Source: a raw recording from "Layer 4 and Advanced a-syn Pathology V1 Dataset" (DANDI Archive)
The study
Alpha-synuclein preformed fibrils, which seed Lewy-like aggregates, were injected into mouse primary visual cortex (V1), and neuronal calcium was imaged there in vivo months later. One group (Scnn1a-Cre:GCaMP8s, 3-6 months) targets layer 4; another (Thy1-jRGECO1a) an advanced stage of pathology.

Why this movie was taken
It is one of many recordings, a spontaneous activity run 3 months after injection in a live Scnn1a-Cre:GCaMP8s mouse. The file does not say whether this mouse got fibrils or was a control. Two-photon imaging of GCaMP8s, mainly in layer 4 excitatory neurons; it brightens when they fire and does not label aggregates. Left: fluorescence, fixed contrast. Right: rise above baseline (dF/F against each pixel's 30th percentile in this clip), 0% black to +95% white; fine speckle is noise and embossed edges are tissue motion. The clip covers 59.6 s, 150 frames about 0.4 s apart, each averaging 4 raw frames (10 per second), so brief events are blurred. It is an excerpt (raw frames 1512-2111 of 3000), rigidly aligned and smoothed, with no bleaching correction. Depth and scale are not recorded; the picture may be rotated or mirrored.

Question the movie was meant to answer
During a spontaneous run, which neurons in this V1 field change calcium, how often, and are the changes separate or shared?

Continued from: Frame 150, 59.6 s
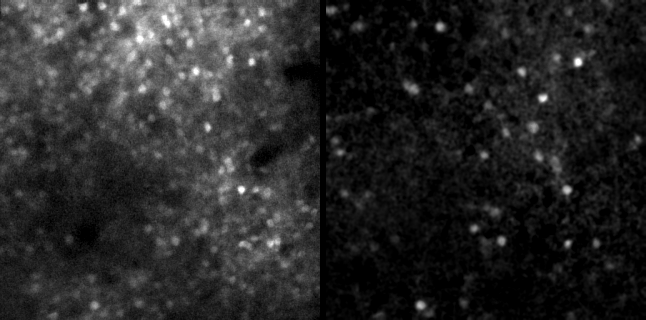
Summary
Layer 4 excitatory neurons receive thalamic and recurrent input, while inhibition restrains them. Spiking admits calcium that brightens GCaMP8s, and pumps then clear it. A minority of neurons was active at any moment and no field-wide burst appeared.

Until about 22 s the imaged depth was fairly steady, and brief rises passed between scattered cells, with a loosely shared rise at 13.6-14.4 s and the quietest moment near 20 s. The tissue then probably shifted in depth: at 22.0-23.2 s the resting pattern of cells changed across the field, drifted back by about 37-42 s, returned near the shifted state at 44-46 s, and settled differently from about 50 s. About as many cells dimmed as brightened, which sparse firing would not produce. Dense-patch cells bright for seconds from 23 s and again at 44-47 s followed these changes closely, so they are not safe evidence of sustained firing or regional movement of activity. Sharper events remained: paired brief rises at 26.0 s, a patch neuron at 30.8 s, three bright-region neurons at 33.2-33.6 s, one at 46 s and two vessel-side neighbours by 49.6 s. Turnover continued to 59.6 s.

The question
Partly answered. Dozens of somata changed brightness, mainly in the bright region, the dense patch and the tissue between them. Sharp changes were mostly separate. Small groups overlapped at 14.0-14.8, 26.0, 33.2-33.6 and 49.6 s, but their members usually then differed. The coordinated groups at 22.4-28.0 and 44.4-45.2 s are probably mainly cells moving into the imaged plane. Some cells were raised repeatedly, such as the soma between the bright region and patch at 0-2, 14-16, near 34 and from 42 s. Exact rates cannot be given: 0.4 s averaging merges spikes, and the baseline is set largely by the first depth, so a cell merely better focused later counts as raised. That may inflate the apparent increase in active cells after 22 s. Nothing here bears on pathology.

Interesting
1. Branch-like calcium appeared beside a bright-region soma at 28.8-29.6 s, around dense-patch somata at 43.6-44.8 s and beside another soma from 48.8 to 54.8 s. The first strengthens with its soma and best suits a neuronal burst; the other two begin during depth changes. Confidence in their identity is low. Faster volumetric imaging with an astrocyte marker would test this.

2. One field-wide pattern of cells came into view twice, at 23-34 and 44-47 s. Body or brain movement, perhaps linked to arousal, is a likely source. I am fairly sure the pattern recurs and that it is not sideways drift, less sure of what moved the tissue. A reference stack, a structural second label and recorded running would separate depth from firing.

3. Some neurons that jumped together later diverged, as the vessel-side pair did after 51 s while depth was fairly steady. Shared input might start firing while cell-specific inhibition, adaptation or recurrent input sets its duration. Confidence is moderate for that pair and low on cause. Depth-corrected traces tested against time-shifted data would help.

